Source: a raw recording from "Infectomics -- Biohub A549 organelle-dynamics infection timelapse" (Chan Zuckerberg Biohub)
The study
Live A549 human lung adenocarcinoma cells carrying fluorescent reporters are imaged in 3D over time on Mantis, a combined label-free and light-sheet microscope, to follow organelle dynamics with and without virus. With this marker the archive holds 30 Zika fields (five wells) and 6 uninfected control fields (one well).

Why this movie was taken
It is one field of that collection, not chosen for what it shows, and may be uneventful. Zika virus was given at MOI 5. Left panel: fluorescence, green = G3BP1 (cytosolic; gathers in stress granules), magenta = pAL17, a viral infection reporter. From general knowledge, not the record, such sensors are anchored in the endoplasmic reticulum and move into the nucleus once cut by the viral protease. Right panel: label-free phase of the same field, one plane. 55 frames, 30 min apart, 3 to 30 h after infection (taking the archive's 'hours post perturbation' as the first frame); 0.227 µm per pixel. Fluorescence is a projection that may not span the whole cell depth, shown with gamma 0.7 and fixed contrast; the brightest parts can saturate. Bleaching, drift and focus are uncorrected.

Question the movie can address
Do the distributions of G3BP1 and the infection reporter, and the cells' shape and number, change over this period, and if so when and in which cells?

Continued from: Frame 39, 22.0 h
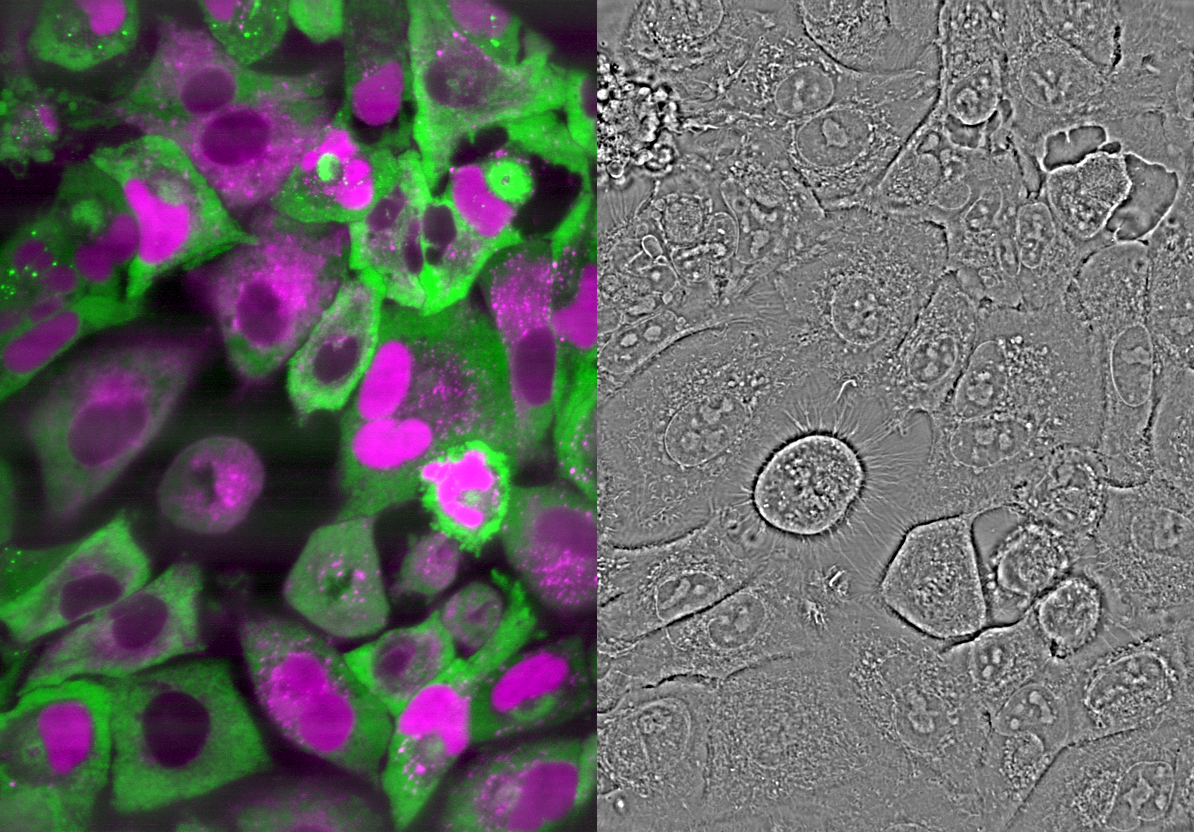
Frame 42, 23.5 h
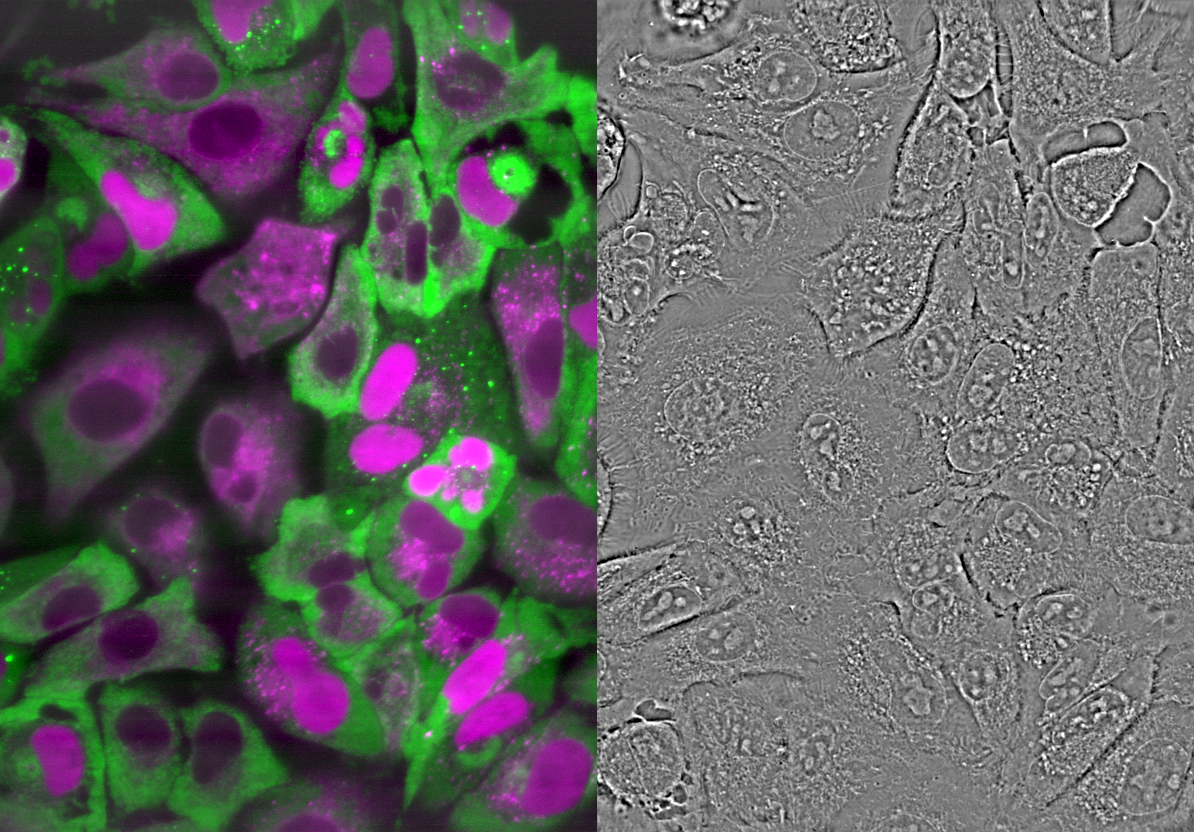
Stress granules have now formed in the binucleate cell, so its translation arrest probably lags well behind viral protease activity. Both nuclei have carried pAL17 since about 20 h with smooth G3BP1. Its cytoplasm turns finely punctate at 22.5 h, and discrete G3BP1 puncta without matching pAL17 lie across it from 23.0 h. I should amend the earlier "without stress granules" reading: here they were delayed, not absent.

Cells with little nuclear pAL17 keep dividing. Both suspected mitoses produced daughters by 22.5 h. One daughter of the large flat cell, only about half an hour after it was first seen, shows small G3BP1 puncta at 23.0 h that persist at 23.5 h, although its nucleus stays low in pAL17. Granules therefore do not always need a filled nucleus: envelope breakdown may just have emptied the reporter from it, or the stress may be unrelated to cleavage.

A strong G3BP1 expresser low in the sheet, still spread at 22.0 h, held a metaphase plate at 22.5 h and was two cells by 23.0 h. Above, a cell loses its nuclear outline and contracts at 23.5 h, probably entering mitosis.

The petal-nucleus cell's margin smooths by 22.5 h while its lobes separate, so its blebbing was reversible. By 23.5 h a pAL17-rich cell at the lower left newly develops clear spaces at its edge, suggesting retraction or blebbing.

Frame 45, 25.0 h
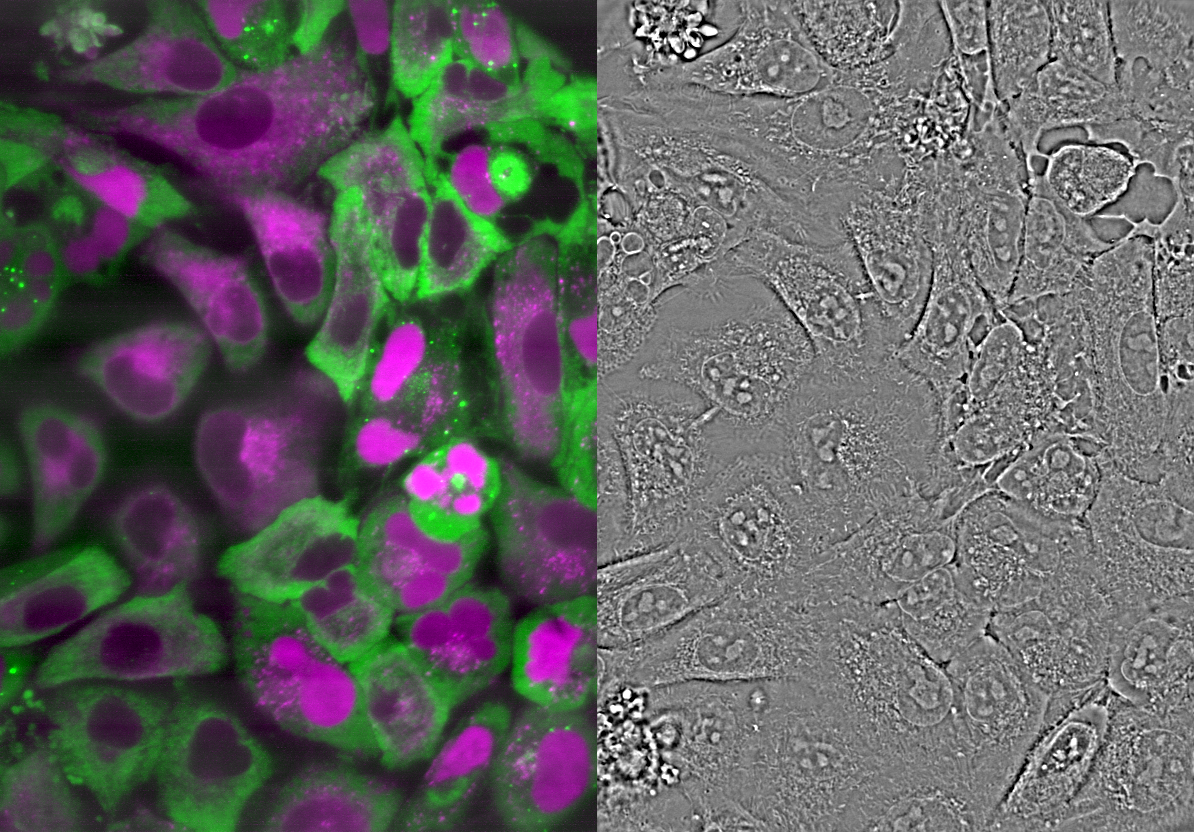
Infection now splits the fate of these cells: two with strong nuclear pAL17 die, while three with low nuclear signal divide. The granule-bearing upper cell with the lobed nucleus was intact at 24.0 h. By 24.5 h it had lost most of both reporters but kept a few G3BP1 puncta and a coherent outline, and by 25.0 h it was a cluster of blebs. Loss of soluble protein before fragmentation suggests an early membrane leak, although lifting out of the imaged depth could also dim it. The lower-left cell collapsed by 24.5 h, so its clear spaces marked terminal injury, unlike the reversible ones elsewhere.

The contracting cell was in mitosis: it was cleaving at 24.0 h and two daughters had spread by 24.5 h. Two more cells rounded around chromosome plates at 24.0 h and divided by 24.5 h.

The binucleate cell keeps its granules as its margin retracts and its lower nucleus indents, probably worsening injury. In the lower sheet, an oval nucleus becomes multilobed without rounding, favouring interphase deformation over missegregation.

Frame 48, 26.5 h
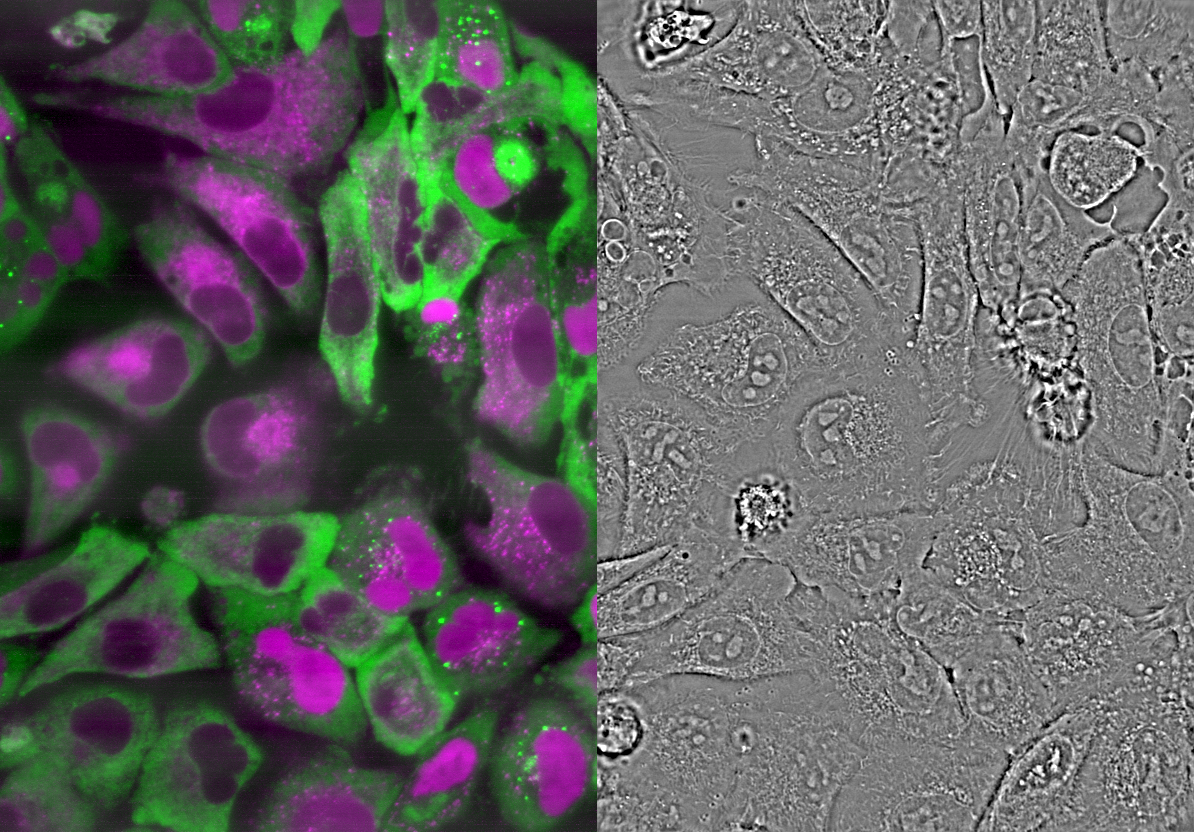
Zika-associated death now removes the binucleate cell and probably its petal-nucleus neighbour. The binucleate cell kept both pAL17-filled nuclei and its G3BP1 puncta at 26.0 h, then by 26.5 h collapsed into blebs around a compact pAL17-rich body, leaving retraction fibres. It thus died about six hours after both nuclei became pAL17-positive and three after granules appeared. Its neighbour's lobes merged into a ring around the central G3BP1 body at 25.5 h and spread apart again at 26.0 h; by 26.5 h the cell is gone, and a second, reporter-poor blebbed cluster nearby is probably its remains. Such near-simultaneous collapse could reflect lost mutual anchorage or coincidence.

Low nuclear pAL17 is not protective. The daughter of the large flat cell that gained G3BP1 puncta at 23.0 h was attached at 25.5 h but a blebbed sphere by 26.0 h, about 3.5 hours after it was first seen as a daughter. Its puncta had thinned before it died, and its nucleus never filled. Infection hidden by the reporter's reset at mitosis, mitotic damage or a bystander cause are all possible. Its sister survives.

Granules appear in pAL17-positive cells low in the sheet, including the recently multilobed one, extending the protease-then-granule sequence. No new division is evident.

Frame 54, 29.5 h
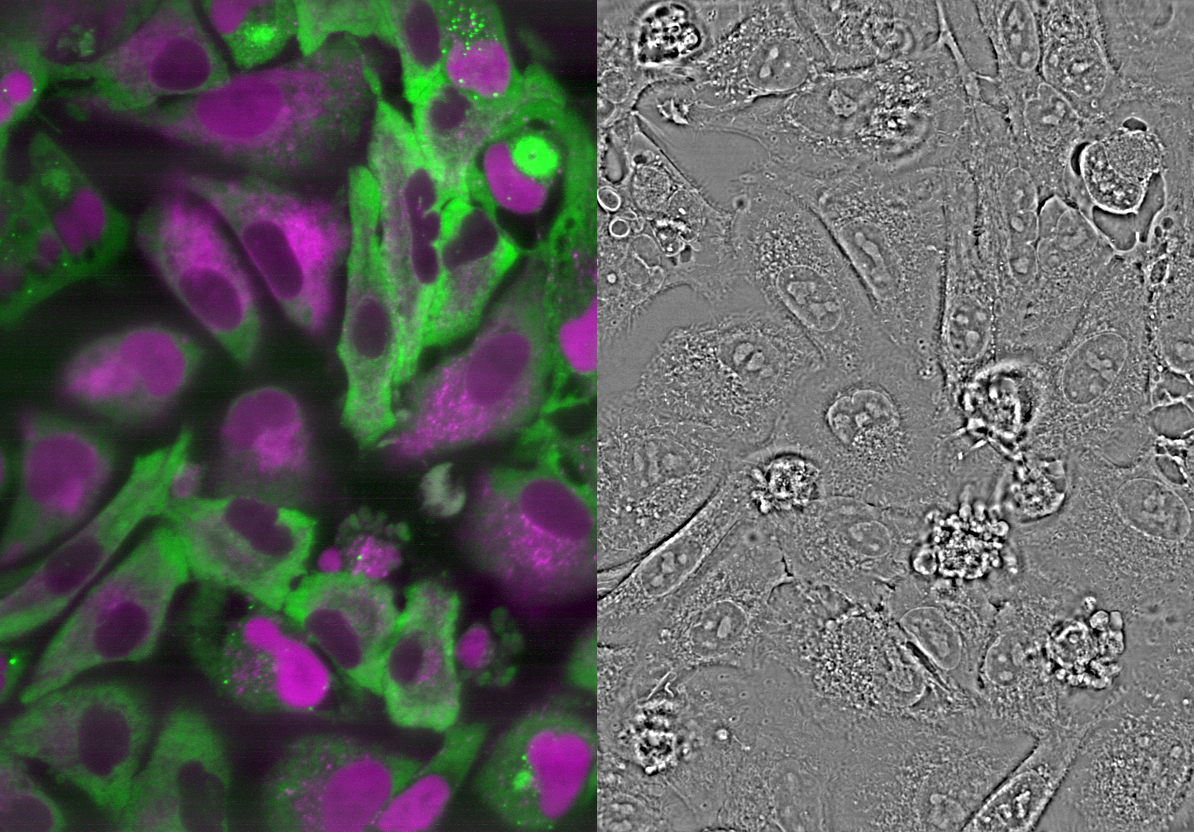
Zika-associated death now reaches the lower sheet, where two cells with strong nuclear pAL17 collapse at nearly the same time. The cell in the middle and the recently multilobed one were still attached with granules at 29.0 h, but by 29.5 h each is a cluster of blebs around compact pAL17-rich bodies. They died about three hours after their granules were noted, close to the binucleate cell's delay. Sustained translational stress may precede death, but granules do not set a fixed clock: the upper cell beside the former gap has held them since 12.5 h and is still attached.

The binucleate cell's pAL17 body splits into two by 27.5 h, then dims, suggesting apoptotic fragmentation. I should correct the "reporter-poor" reading of its neighbour's remains: that cluster shows both reporters brightly at 27.0 h, so it had probably been outside the imaged depth.

A survivor with low nuclear pAL17 extends into the vacated space. In several mid-sheet cells and the large upper one, nuclear pAL17 rises modestly, perhaps later infection becoming detectable. At the lower edge a low-pAL17 cell rounds on retraction fibres at 28.0 h and has respread by 28.5 h. That speed fits mitosis rather than injury, so some cells probably still cycle, though daughters are not clearly resolved at the field's edge.

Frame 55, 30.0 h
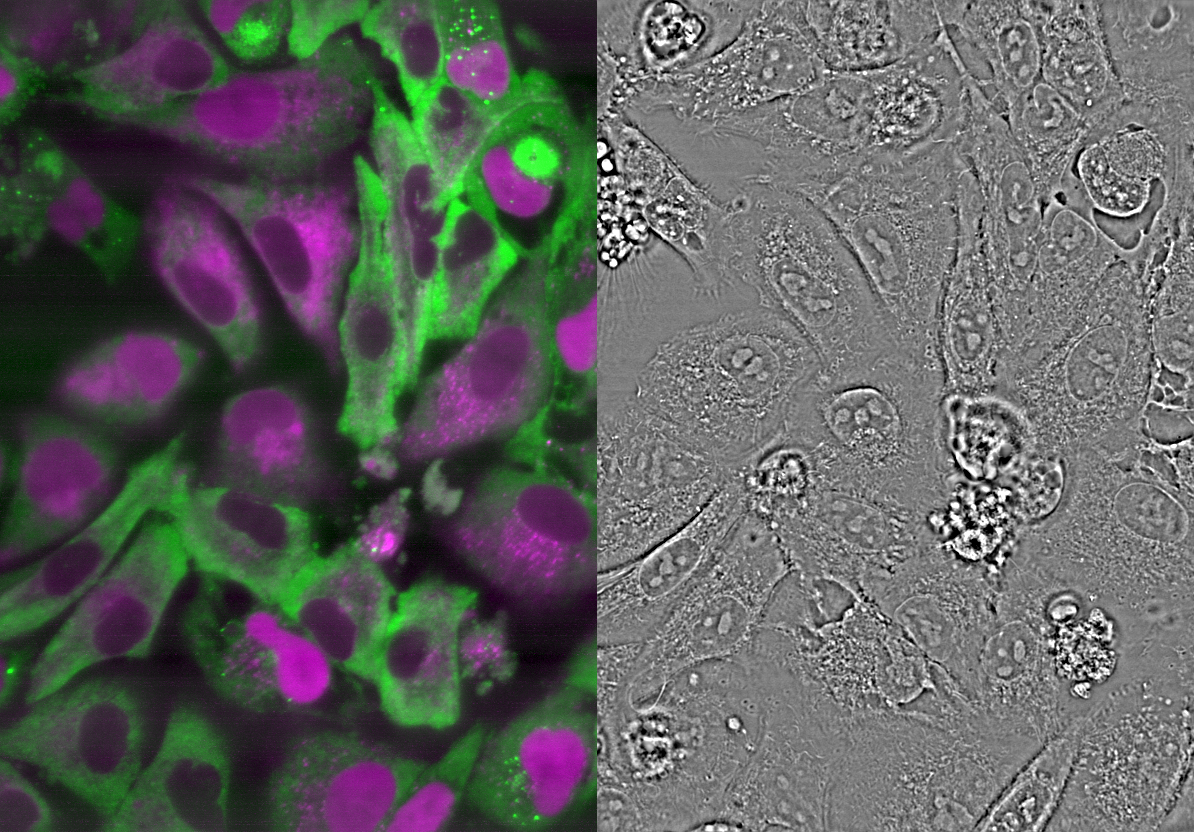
The left-edge cell that formed granules among the first, at 12.5 h, has finally died. At 29.5 h it was spread, with lobed nuclei and G3BP1 puncta; by 30.0 h phase shows a heap of bright blebs with newly exposed retraction fibres, and its G3BP1 is rough and clumped, with puncta still inside. It lived with granules for about 17 hours, so granules alone do not kill quickly.

Its neighbour stays attached, with a smooth outline, a pAL17-positive nucleus and unchanged diffuse G3BP1. Its bright G3BP1 body matches a round, grainy domain pressed on the nucleus in phase, which looks like gathered organelles and is perhaps a replication compartment. More tiny G3BP1 puncta are visible in it at 30.0 h, so granules may be starting there, although its nucleus took up pAL17 very early.

The middle dead cell's remains compact around a bright pAL17 body as the lower one's body breaks into dimmer patches, so apoptotic remnants are still rearranging. Discrete G3BP1 granules become more numerous in the pAL17-rich cell at the lower right, and the survivor with the constricted nucleus retracts its upper margin.

Across the movie, nuclear pAL17 usually precedes granules and then death, fitting Zika, while low-signal cells kept dividing. The low-signal deaths, reversible blebbing and long-lived granule-bearing cells show that this order is not strict.

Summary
Zika makes its proteins at the ER, where its protease should release pAL17 to the nucleus. Blocked translation initiation gathers G3BP1 into stress granules. From 3 to about 8 h, A549 cells spread, migrated and divided, with G3BP1 dispersed and pAL17 mostly perinuclear. From about 8 h pAL17 filled several nuclei in the upper sheet and kept rising, and the first convincing granules appeared at 12.5 h in two separated cells. The population then diverged. Cells with low nuclear pAL17 kept dividing until at least 24.5 h, while pAL17-rich cells accumulated granules, retracted or deformed their nuclei. A death at 16.0 h occurred with low nuclear pAL17; deaths fitting Zika followed at 22.0, 24.5–25.0, 26.5, 29.5 and 30.0 h. The binucleate cell showed the order best: pAL17 in both nuclei by 20 h, granules by 23.0 h, collapse by 26.5 h. By 30 h, blebbed remains lay among survivors, some still with granules or strong nuclear pAL17.

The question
The movie answers this largely. Both reporters clearly redistribute, in a subset of cells: compare dark nuclei at 3.0 h with partly filled ones at 9.0 h, pAL17-filled nuclei and scattered G3BP1 puncta at 14.5 h, then more pAL17-rich cells at 22.0 h. The area of strongly pAL17-filled nuclei grew from about 65 µm² at 4.5 h to about 500 at 9.0 h and 1,170 at 21 h; in three uninfected fields, all from one well, it stayed below about 170 at the times sampled, with no granules like these seen. A Zika field from another well rose on the same schedule. The redistribution therefore goes with the virus, though each individual death need not. Lobed and petal-like nuclei also occur uninfected. Shape changes early through mitosis and spreading, and later through retraction and blebbing. Cell number rises by division early and is eroded by death from 16 h, mainly after 22 h; I made no full count, and cells cross the field's edges. Projection leaves some nuclear signals ambiguous.

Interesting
1. Several pAL17-rich cells hold a bright, often ring-like G3BP1 body against an indented or lobed nucleus. One is faintly visible by 11.5 h and becomes one of the brightest objects by 30.0 h; another coincides with a round, grainy domain in phase. A viral replication compartment is a good candidate, since Zika concentrates ER beside the nucleus (PMC10754076) and G3BP1 is found in its replication complexes (PMC6613768). I am confident of the structure and unsure of its identity. Staining for NS3, double-stranded RNA, ER, Golgi and centrosome would test it, beside uninfected cells.

2. The divisions I followed were in cells with low nuclear pAL17. Infection might arrest the cycle, or dividing cells might simply be less infected; envelope breakdown also resets the reporter. One daughter gained granules by 23.0 h, soon after birth, and died by 26.0 h with a dark nucleus, so a low signal does not prove health. My confidence is moderate. Tracking lineages with a FUCCI cell-cycle reporter and a viral-antigen stain in infected and control fields would separate these.

3. Cells live very different times with granules: about 2 h in the upper-left cell, 3 to 4 h in several others, 17 h in the lobed left-edge cell, and over 17 h in the cell beside the former gap, still attached at 30 h. I am confident of these times to within a frame or two. Granules may rise and fall with translation in some cells and mark terminal arrest in others. A live translation reporter with a caspase sensor would separate these.

